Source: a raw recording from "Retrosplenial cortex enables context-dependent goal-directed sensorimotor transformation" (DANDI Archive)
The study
Thirsty head-fixed mice learn to lick for water within 1 s of a 3 ms deflection of one whisker, but only while one of two background noises plays (alternating every 20 trials). Licking after a 10 ms tone is always rewarded. The authors ask how context changes cortical activity flow from sensation to movement.

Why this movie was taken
It is one of many widefield sessions, not chosen for its content. Awake mouse RD043 (female, P84, C57BL/6); left dorsal cortex through the cleared skull. GCaMP6f in layer 2/3 excitatory neurons (line inferred): brighter means more population calcium, but blood volume also alters brightness. Single panel of dF/F minus each pixel's 25th percentile, -1.9% (black) to +3.7% (white); no haemodynamic, motion or bleaching correction applied here. Anterior right, lateral up, midline along the bottom (may be rotated or mirrored); the top right corner is outside the brain. Fifteen 100 Hz frames averaged per frame (0.15 s), smoothed, enlarged 2x; pixels 27.8 µm. Approximate atlas positions (x, y %): whisker S1 (36,42), whisker S2 (34,26), tongue/jaw M1 (74,52), whisker M1/M2 (70,81), retrosplenial (43,90). Brown noise (whisker rewarded): whisker deflection 2.9 s, first lick ~3.4 s, water; no-stimulus trials 12.6 and 21.1 s, no lick response. Other movements unlisted.

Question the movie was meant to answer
Does cortical fluorescence change around the whisker, lick and no-stimulus events, and if so where and when?

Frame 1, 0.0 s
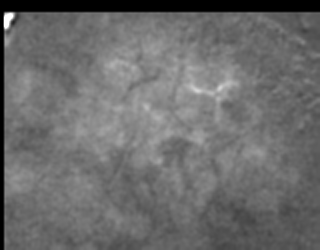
The left dorsal cortex of an awake mouse is seen here as a sheet of layer 2/3 excitatory neurons carrying GCaMP6f, so each patch of brightness pools calcium from many cell bodies and their processes. A whisker deflection normally sends a volley through brainstem and thalamus to whisker S1; S1 excites whisker S2 and whisker motor cortex, and tongue/jaw motor cortex takes part when the animal licks. In this session brown noise tells the mouse that a whisker touch earns water, so the same touch should be turned into licking. The coming deflection at 2.9 s, and later trials with no stimulus, test which areas follow sensation, movement or neither.

For now the cortex is in its ongoing awake state, almost 3 s before the deflection. Activity is weak and patchy: lateral and central cortex around whisker S1 and S2 sits slightly above the medial frontal region near whisker M1/M2, but no area stands out as a focal response. The slight unevenness probably reflects spontaneous activity or small unlisted movements. The sharp, branching bright and dark lines follow surface vessels, so they more likely report blood volume or brain motion than neuronal calcium.

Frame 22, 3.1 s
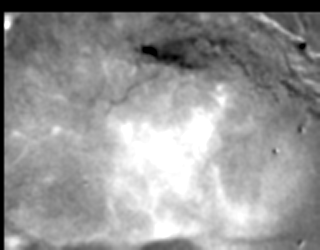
Cortex enters a strongly active state that starts before the whisker is touched, so the deflection cannot be its only cause. Until about 2.1 s there are only weak, shifting posterior and central patches, consistent with spontaneous activity. By 2.7 s central and medial sensorimotor cortex, probably limb and trunk, has jumped by about 1%.

A second step follows the touch. In the frame that spans the deflection, the largest rise anywhere is a small focus at the anterior-medial edge of whisker S1; by 3.0 s a spot near whisker S2 and cortex near whisker M1/M2 rise too. Whisker touch normally recruits S1 and S2 and then frontal areas (PMC8285666), so this may be the touch volley, though similar foci arise spontaneously, as one anterior to whisker S1 did at 2.1 s. At 3.1 s, about 0.2 s after the touch, limb and trunk cortex exceeds the display range and tongue/jaw M1 climbs by 0.8% with its surroundings. The first lick is still 0.3 s away.

Movement or arousal probably began the surge; touch and lick preparation may have enlarged it. The brain shifts from 3.0 s, with a sharp dark lateral patch and a bright midline. A calcium-insensitive GFP mouse shows the same pair during licking, so neither establishes suppression or firing.

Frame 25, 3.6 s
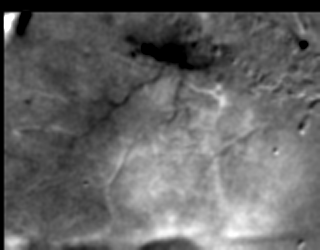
The central sensorimotor surge ends just as licking begins, so it does not simply follow the lick movement. Its posterior edge near whisker S1 weakens by 3.3 s, while the more anterior part stays above the display range. The steepest fall then comes by 3.5 s, around the first lick at about 3.4 s. This speed suits GCaMP6f decaying once population firing drops.

Tongue/jaw M1 peaks at 3.3 s, about 1% above its level at the touch, then falls by 3.6 s. A rise between touch and first lick fits preparation or initiation of licking better than feedback from it. It is not a distinct focus, however, so light scattered from the neighbouring surge or brain displacement may contribute. Whisker S1 and S2 lose signal.

The midline and cortex near whisker M1/M2 outlast the central surge, but only while the brain stays shifted, as the persisting lateral dark patch shows. A GFP mouse brightens along the midline in the same way when it licks, so this need not be frontal firing.

Posterior and lateral cortex darkens broadly by 3.6 s. Displacement and a delayed increase in blood volume probably both contribute, so this is not proof of inhibition. The sharpened paired edges along vessels suggest brain movement, perhaps from licking.

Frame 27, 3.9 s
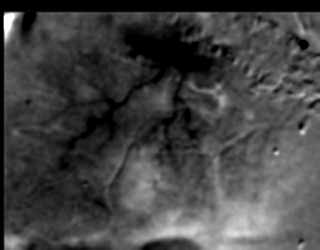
Blood supply now appears to be catching up with the earlier neuronal surge. Surface vessels running from lateral cortex across whisker S1 and central sensorimotor cortex darken and broaden steadily through 3.9 s, and finer branches emerge. This tree-like pattern, about 1.2 s after central cortex began to brighten, fits arteriolar dilation: extra haemoglobin absorbs excitation and emitted light. It strengthens the earlier blood-volume explanation. Because a darkening vessel crosses whisker S1, the fall there cannot be read as inhibition.

Calcium is probably also decaying, but unevenly. A compact patch medial to whisker S1, probably hindlimb or trunk cortex, brightens slightly at 3.8 s while its anterior neighbours fade, then dims by 3.9 s. That may be a brief second bout of activity from body movement. The midline and cortex near whisker M1/M2 remain raised but are declining, with the brain still shifted. Tongue/jaw M1 falls below its level before the touch, so its rise ended at the start of licking and was not sustained through it, though blood could mask a small continuing signal.

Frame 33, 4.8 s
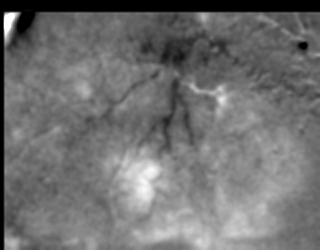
The vascular response partly recedes while a small part of sensorimotor cortex becomes active again. Darkening along the surface vessels is deepest at about 4.1 s, roughly 1.4 s after central cortex began to brighten. The branch crossing whisker S1 clears first. The more anterior branches brighten together with the tissue around them but stay about 0.8% darker than it, so they probably remain dilated. The broad brightening, including the diffuse rise that reaches tongue/jaw M1, may combine falling blood volume in small vessels with renewed calcium.

The compact patch medial to whisker S1, probably hindlimb or trunk cortex, behaves differently: it dims at 4.1 s, then climbs from 4.5 s to become the strongest focus at 4.8 s. Its restricted shape and late, steep rise suggest local calcium, probably from a new limb or postural movement. The lateral dark patch shrinks abruptly after 4.7 s, too fast for blood alone, so the brain probably shifted back. The midline band is still raised; it has lasted as long as that shift, so displacement probably supplies much of it.

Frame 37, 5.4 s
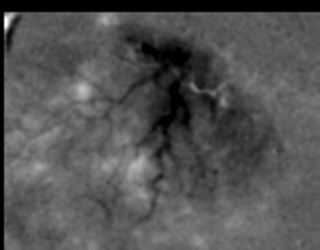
The second bout of sensorimotor activity peaks and winds down, and a new wave of blood filling follows. The patch medial to whisker S1, probably hindlimb or trunk cortex, is strongest at 5.0 s, then fades to a modest remnant by 5.4 s. Paired edges along the anterior lateral brain margin are strong at 5.0 to 5.1 s and gone by 5.3 s, so the brain was moving around the peak, supporting a body movement.

The main branches never fully cleared, and vessel and tissue darken steeply from 5.1 s. The branch bordering the active patch changes most clearly: from 5.1 s it becomes darker than the tissue beside it while that tissue is still bright. That is under a second after the patch began rising, consistent with arteriolar dilation. The tree extends well beyond the patch, so arousal or wider activity may contribute. Tongue/jaw M1 also darkens diffusely; blood in small vessels is likely, but reduced firing cannot be excluded.

A small focus posterior and lateral to whisker S1 peaks with the patch at 5.0 s but outlasts it, and persists after the margin edges vanish, so it is probably local calcium rather than displacement. Whisker S1 itself shows no new focal response.

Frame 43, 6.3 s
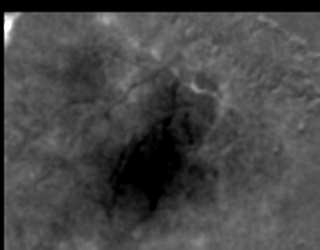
Blood now fills the tissue that was most active a second earlier, the local side of neurovascular coupling. The remnant of calcium signal medial to whisker S1, probably hindlimb or trunk cortex, fades by 5.8 s. The vessel bordering that patch is already dark by 5.6 s; the tissue between the branches follows from 5.7 s until, by 6.3 s, darkness covers the patch and its anterior neighbours below the display range. That is about 1.3 s after the calcium peak. Vessel-first, tissue-later order suggests arteriolar dilation followed by filling of smaller vessels; reduced firing could add to the darkening but cannot be separated.

The focus posterior and lateral to whisker S1 shows the same sequence in miniature: its signal fades by 5.9 s and the same spot is a faint dark patch by 6.3 s, again about 1.3 s after its peak.

The lateral trunk thins and clears as its medial territory darkens, and tongue/jaw M1 partly recovers, so the wider dilation is receding while the local response grows. The lateral dark patch shrinks abruptly by 5.6 s as paired edges appear along the anterior lateral margin, indicating another brain shift, perhaps with movement.

Whisker S1 shows no focal calcium rise.

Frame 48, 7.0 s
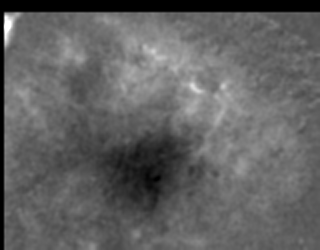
Blood volume over the recently active sensorimotor cortex crests and begins to drain, while lateral and anterior cortex turns brighter. Darkening over the patch medial to whisker S1 holds below the display range until about 6.6 s, roughly 1.6 s after its calcium peak, then lifts quickly from 6.8 s. The lateral branches, nearest the feeding trunk, match the tissue around them by about 6.5 s, whereas the branch bordering the patch is still darker than its tissue at 7.0 s. Recovery therefore spreads from lateral cortex toward the patch; it does not show vessels emptying before tissue within the patch. That fits wider dilation ending first and demand persisting where activity was strongest.

Falling blood volume explains part of the wider brightening. The jump between 6.9 and 7.0 s, however, lifts cortex between whisker S2 and whisker S1, a small area anterior to it, probably tongue/jaw S1, and tongue/jaw M1 together. That is fast for blood alone, so new calcium activity, perhaps with an unlisted orofacial movement, probably contributes. No listed event occurs here, and the rise is too broad to call a whisker response.

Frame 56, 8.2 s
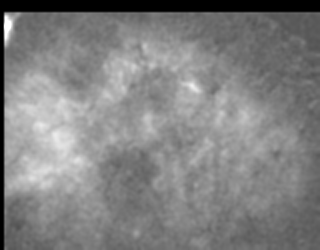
Posterior cortex becomes active as the sensorimotor blood response finishes draining. The territory behind whisker S1, probably visual and neighbouring association cortex, is only slightly raised at 7.8 s, then climbs quickly through 8.1 s and is the strongest area by 8.2 s. Its rise within about 0.4 s suits a rise in population calcium better than slow vascular recovery. Its medial limit is fairly sharp, with the cortex toward retrosplenial staying darker, which suggests an areal border. With no listed event here, spontaneous activity, an eye movement or an arousal change are all possible.

The dark core medial to whisker S1 lightens most between 7.2 and 7.5 s, lingers in its posterior part, and is faint by 8.2 s, consistent with small vessels emptying last.

Cortex between whisker S2 and S1 stays raised until about 7.8 s, then dims just anterior to whisker S1. That plateau makes the earlier rise look less like one brief calcium burst; sustained activity or low blood volume could both contribute.

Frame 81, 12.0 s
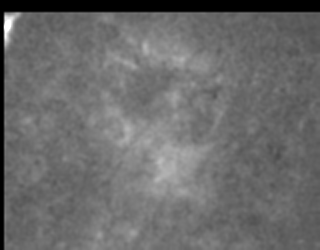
Cortex settles from broad activation into a quieter state, broken by local bouts. The posterior surge largely fades by 8.9 s, as expected when firing drops and GCaMP6f decays, and the dark sensorimotor core merges with its surroundings, so blood there has probably drained. Somatosensory cortex stays active longer: whisker S1 peaks at 9.0 s and tongue/jaw S1 and whisker S2 at about 9.1 s, without any listed touch or lick, then all fall by 9.6 s. A face or whisker movement could drive them together. The wider dimming through 10.8 s is slower and lacks the earlier strong vessel tree, so it probably reflects falling activity with some blood change.

Smaller patches then come and go in different places. Cortex medial to whisker S1, probably hindlimb or trunk, brightens compactly at 10.8 s. At 11.4 s a larger patch at and anterior to whisker S1 is bright together with a small focus between tongue/jaw M1 and whisker M1/M2. Connected sensory and motor areas may co-activate spontaneously; a small movement could also do this. By 12.0 s both have faded, while the medial patch is broader. All precede the no-stimulus trial, so this is the background for judging it.

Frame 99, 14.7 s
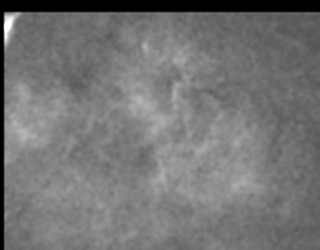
Through the no-stimulus trial at 12.6 s, cortex keeps producing small local bouts and shows no sensorimotor surge like the one around the whisker trial. That fits the absence of licking, but one trial cannot show whether the earlier surge came from touch or movement.

The bouts change place. The patch medial to whisker S1 strengthens at 12.2 s and fades by 12.8 s, a small posterior focus, probably visual cortex, appears at 12.4 s, before trial onset, and patches at and anterior to whisker S1 brighten at 13.3 s. Tongue/jaw M1 and the frontal cortex just medial to it climb from about 12.3 s, before the trial starts, reach about 1% at 12.6 s and stay raised beyond 13.8 s. The mouse does not lick, so modest activity in tongue/jaw M1 is not enough to produce a lick. A lateral patch anterior to whisker S2, possibly face cortex, persists throughout.

Posterior cortex darkens by 13.8 s, then brightens between 14.3 and 14.7 s. The dip could be lower firing or blood following the earlier focus; the quick rise suggests calcium. By 14.7 s, a strip anterior to whisker S1 and cortex near whisker M1/M2 are raised together, so sensory-motor coactivation here needs no delivered touch.

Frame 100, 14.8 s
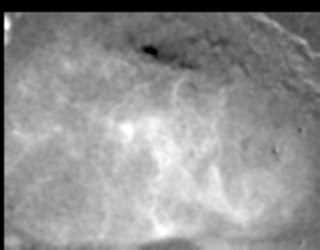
Sensorimotor cortex abruptly enters a second widespread active state, this time with no listed touch and more than 2 s after the no-stimulus trial began. Within about 0.15 s, cortex anterior and medial to whisker S1, probably limb and trunk, brightens by 1.4 to 2%, along with a band reaching the midline and the area near whisker M1/M2. Whisker S1 and S2 also rise by about 0.9%, their fastest rise outside any touch, while tongue/jaw M1 gains only about half that. A rise this abrupt is too fast for blood volume, and its areal shape suits a synchronous rise in population calcium.

The lateral dark patch and the paired edges along the anterior lateral margin return at the same moment, so the brain shifted and the mouse probably began a body movement. In a GFP mouse, such a shift alone brightens the midline by as much in one step, so the midline and medial frontal part is the least certain. The resemblance to the surge around the whisker trial strengthens the view that movement or arousal contributed strongly to that one. A compact, very bright spot at the medial edge of whisker S1 may be a local sensory focus, although displacement could sharpen it.

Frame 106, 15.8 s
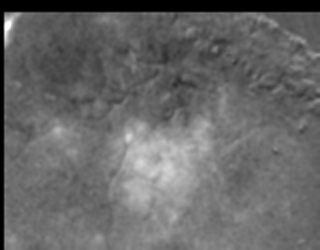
The sensorimotor surge peaks at 15.0 s and then breaks down, leaving activity concentrated medial and anterior to whisker S1, probably in limb and trunk cortex. At the peak, this cortex exceeds the display range, joined by the midline and cortex near whisker M1/M2. Most of it falls sharply by 15.2 s, suiting GCaMP6f decay after synchronous firing stops. Whisker S1 and S2 return to about their level before the surge by 15.3 s, while limb and trunk cortex stays high. A compact patch there strengthens from 15.5 s and has extended anteriorly by 15.8 s, so local firing probably continues, perhaps with an ongoing movement or posture change. A small focus behind whisker S1 also persists.

The lateral dark patch persists until 15.5 s and is largely gone at 15.6 s, so the brain probably shifted back. Midline and frontal signal drops in the same step; displacement therefore probably inflated it here, and perhaps around the whisker trial too. Vessel lines crossing whisker S1 at 15.8 s are dark on one edge and bright on the other, as displaced vessels are, so they do not yet show dilation.

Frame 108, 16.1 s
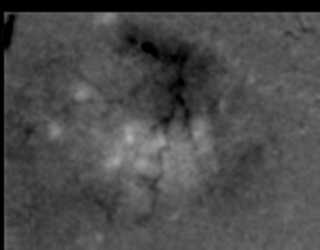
Arteriolar dilation now takes hold after the second surge, while calcium in the underlying sensorimotor cortex declines. The vessel trunk anterior to whisker S2 darkens by 15.9 s and is below the display range in places at 16.1 s, about 1.3 s after surge onset. Its branches deepen toward the active patch and finer ones appear within it. That delay resembles the one around the whisker trial, so this vascular response needs neither a delivered touch nor reward.

The patch medial and anterior to whisker S1, probably limb and trunk cortex, loses brightness broadly, including between vessels. Decaying calcium and filling small vessels probably both contribute. Its posterior part holds up better, and small foci there and behind whisker S1 may mark local residual firing.

The edges along the anterior lateral margin vanish by 15.9 s as the brain shifts, and the lines across whisker S1 vanish with them, leaving no clear dilation there yet.

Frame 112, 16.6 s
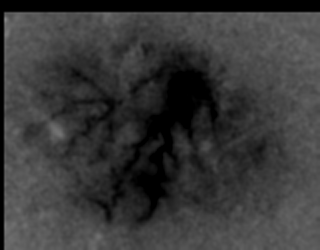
Sensorimotor cortex fires one more brief bout before vascular filling overtakes it. Part of the patch medial and anterior to whisker S1, probably limb and trunk cortex, brightens again at 16.2 s after its dip at 16.1 s. The brain-margin edges hold steady across that step, which favours calcium over displacement. Its posterior part fades first, while the anterior strips between vessels hold up until 16.4 s. A focus posterior and lateral to whisker S1 peaks in the same bout, as it did with the body-movement bout at 5.0 s, so the two places may be recruited together.

From 16.4 s dilation spreads steeply. The trunk anterior to whisker S2 broadens below the display range, medial branches thicken and merge with the tissue around them, and by 16.5 s a separate fan of branches emerges across whisker S1, where no margin edges accompany it, so dilation has reached there. The tissue between vessels also darkens by 16.6 s, probably from calcium decay plus small-vessel filling, so it does not show inhibition.

A small posterior focus, probably visual cortex, outlasts the patch through 16.5 s, suggesting separate local firing.

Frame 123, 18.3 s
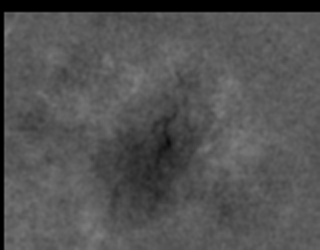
Blood filling crests at about 17.0 s, when small vessels have merged with the main branches over limb and trunk cortex and toward whisker S1. This is later after surge onset than around the whisker trial, probably because the 16.2 s bout prolonged the drive to dilate.

Tissue between the branches then brightens abruptly by 17.2 s and stays bright at 17.4 s, while the vessels themselves remain dark. Rapid draining would hardly spare the feeding vessels, so a brief calcium bout probably contributes. Edges at the anterior lateral margin at 17.2 s suggest a brain shift, perhaps with movement, but the brightening outlasts them. A far posterior focus, probably visual cortex, rises with it and fades by 17.7 s.

From 17.7 s the tissue between branches is dim again and the lateral trunk clears first. By 18.3 s a diffuse core remains medial and anterior to whisker S1, with a feeding branch still visible inside it and still darker than the tissue on either side. Recovery thus runs from the lateral trunk toward the most active cortex, and vessel and tissue there lighten together, again without touch or reward.

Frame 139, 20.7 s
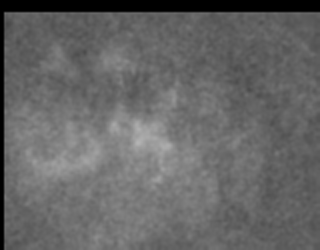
Cortex returns to short local bouts as blood finishes draining, so the period before the 21.1 s no-stimulus trial is not silent. The core over limb and trunk cortex and the branch within it lighten together through 19.1 s and are gone by 19.5 s, consistent with dilation ending there last.

Activity meanwhile changes place within fractions of a second. A strip in whisker S1 brightens at 18.8 s; by 19.1 s cortex anterior to it and a band from lateral frontal cortex into tongue/jaw M1 are raised. A posterior lateral focus, possibly auditory or association cortex, peaks at 19.5 s. By 20.0 s, probable visual cortex and tongue/jaw M1 are active together; only the posterior signal persists. At 20.6 s small foci appear together near whisker S2 and at the medial edge of whisker S1, with no touch delivered, so this sensory pair can co-activate spontaneously or with self-generated whisker movement. The patch medial and anterior to whisker S1, probably limb cortex, strengthens by 20.7 s.

These compact, quick changes suit calcium better than blood. Tongue/jaw M1 activity could accompany an unlisted orofacial movement, but spontaneous sensory-motor coactivation is equally possible. No widespread surge or new vessel tree appears.

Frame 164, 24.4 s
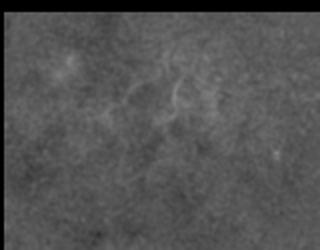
Through the second no-stimulus trial, at 21.1 s, cortex keeps producing small local bouts, with no widespread surge in the frames around its onset. By 21.3 s the limb and trunk patch has faded and a focus anterior to whisker S1 is raised. At 21.9 s tongue/jaw M1 rises weakly without a lick response, so slight activity there is not specific to licking.

Activity then strengthens as it changes place. A compact spot at whisker S1's medial edge appears at 22.4 s together with limb and trunk cortex and lasts about 0.3 s. It lies where the spot at 14.8 s was, and the brain margin is steady now, which supports a neuronal source for both. A posterior lateral focus, probably auditory or neighbouring cortex, brightens from 22.8 s and peaks at 23.1 s. As it fades, a band anterior and medial to whisker S1 rises from 23.3 s and limb and trunk cortex peaks at 23.6 s. Edges at the brain margin at 23.3 s suggest movement. By 23.9 s the strongest patch is more medial, probably hindlimb or trunk; by 24.4 s it is gone, while the posterior lateral focus lingers weakly.

Vessel courses anterior to and across whisker S1 now appear as thin bright lines. They probably hold less blood than when dilated, though slight displacement remains possible.

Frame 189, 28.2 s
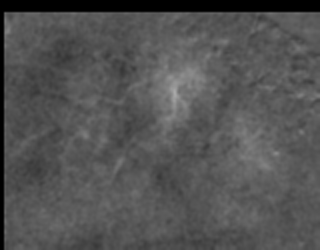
Cortex keeps moving between local bouts with no listed event, and one bout grows large. Tongue/jaw M1 rises from 24.8 s. At 25.1 s a compact focus fires anterior and medial to whisker S1, several tenths of a millimetre anterior to the earlier spots at whisker S1's edge, so it is probably a different site. By 25.8 s tongue/jaw M1's anterior edge peaks together with cortex anterior and lateral to whisker S1, probably tongue/jaw or other orofacial S1.

At 26.4 s a posterior lateral patch, probably auditory, is bright along with a band medial to whisker S1. Limb and trunk cortex then jumps to its peak at 26.7 s, before margin edges appear at 26.9 s, so calcium leads the visible brain shift and a body movement probably follows or grows with it. Tongue/jaw M1 darkens meanwhile, by 1% or more from its peak; blood following its own bout or lower firing could explain that.

The limb patch is gone by 27.6 s and darkness is broad. No dark vessel tree forms, although medial branches lose some brightness relative to the tissue beside them, so only weak dilation is likely; lower firing may contribute. At 28.2 s the orofacial and tongue/jaw pair returns, more strongly laterally. This repeated pairing suggests linked sensory-motor activity, perhaps with face or tongue movement.

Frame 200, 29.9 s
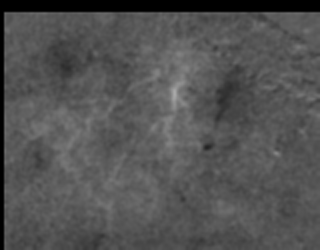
Activity passes through a series of cortical areas with no listed touch, sound or lick. The orofacial and tongue/jaw pair separates by 28.5 s: tongue/jaw M1 falls quiet while the orofacial focus shrinks medially. By 28.8 s, cortex behind whisker S1, probably visual or association, brightens with a band reaching anterior and medial to whisker S1. Two adjoining posterior lateral foci appear by 29.1 s, one probably auditory and the brighter one between auditory cortex and whisker S1. They are strong at 29.3 s and nearly gone at 29.4 s, a fall so quick that only brief population calcium, or a small displacement added to it, would fit. A small focus anterior and medial to whisker S1 follows at 29.6 s, then orofacial cortex rises clearly at 29.9 s without its tongue/jaw partner, so that coupling is not fixed. This order may be a travelling state or unrelated bouts.

A vessel course lateral to tongue/jaw M1 darkens from 29.1 s and broadens by 29.6 s, about 1.4 s after the pair. That delay fits local dilation, although lower firing could add to the darkening.

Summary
Layer 2/3 excitatory neurons in the awake dorsal cortex produced brief, shifting bouts of calcium, and blood vessels followed the largest ones with delayed dilation. Central and medial sensorimotor cortex, probably limb and trunk, began a surge by 2.7 s, before the 2.9 s whisker deflection. It grew sharply after the touch, peaked at 3.1 to 3.3 s and fell steeply by 3.5 s, around the first lick. Vessels filled, darkest at about 4.1 s. A second bout in a compact patch peaked at 5.0 s and was followed by darkening of its bordering vessel (from 5.1 s), then of the tissue itself (6.3 s). Posterior cortex, probably visual, became active near 8.2 s and somatosensory cortex near 9.0 s.

Only small local bouts surrounded the 12.6 s no-stimulus trial. A comparable surge at 14.8 to 15.0 s, with signs of brain movement, came without listed touch or lick. Activity recurred at 16.2 s and dilation crested near 17.0 s. From about 19 s to the end, local bouts moved among sensorimotor, orofacial, visual and probable auditory areas. The largest, in limb and trunk cortex at 26.7 s, did not match those surges.

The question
This movie answers partly. Fluorescence clearly changes around the whisker trial. Limb and trunk cortex rises before the touch, so movement or arousal probably began the surge. In the frame spanning the deflection, the largest rise is a focus at whisker S1's anterior-medial edge; whisker S2 and whisker M1/M2 rise at 3.0 s. That order fits a whisker response, and in another rewarded trial of this mouse whisker S2 and M1/M2 rose at the same delay from a quiet cortex. But similar S1-edge and S2 foci appear at 14.8 and 20.6 s without touch, so one trial cannot prove it. Tongue/jaw M1 climbs by about 1% to its highest level of the movie at 3.3 s, just before the first lick, then falls as licking starts; scatter or displacement may contribute. Midline brightness from 3.1 to 4.8 s accompanies a brain shift, and a calcium-insensitive GFP mouse shows the same during licking, so it is weak evidence for frontal firing. The later vessel darkening is probably haemodynamic. Frames around 12.6 and 21.1 s show ongoing local bouts without a surge; tongue/jaw M1 reaches 1% at 12.6 s with no lick. Data uncorrected for blood and motion cannot fully separate sensation from movement or test context.

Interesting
1. The vessel beside the active patch darkens from 5.1 s, before the tissue (5.6 to 6.3 s). Recovery does not mirror this: lateral branches clear first, but a branch in the core fades with its tissue (7.0 s; 18.3 to 19.1 s). This could mean arterioles dilate before small vessels fill, with dilation ending last where activity was strongest. Dilation is fairly certain; the order is less so, because calcium decay also dims tissue and single-vessel work in mouse somatosensory cortex found no fixed sequence between compartments (PMC8270975). Green-reflectance imaging at a haemoglobin isosbestic wavelength, or two-photon measurement of vessel diameter, would test it.

2. Orofacial cortex and tongue/jaw M1 brighten together at 25.8 and 28.2 s without listed licks, but orofacial cortex rises alone at 29.9 s. The pair may accompany small face or tongue movements, or reflect flexible spontaneous coupling. Confidence is low to moderate. Face video and correlations across many sessions would distinguish these.

3. A posterior lateral focus, probably auditory or neighbouring cortex, peaks 0.3 to 0.5 s before limb and trunk cortex twice (23.1 then 23.6 s; 26.4 then 26.7 s), and the second limb bout precedes visible brain movement. This could be a travelling state, arousal or a self-made sound before a body movement, or coincidence; at 19.5 and 29.3 s the focus is not followed by a large limb bout. Confidence is low. Body video, microphone recordings and comparison with shuffled event times, using blood-corrected data and mapped auditory areas, would test it.

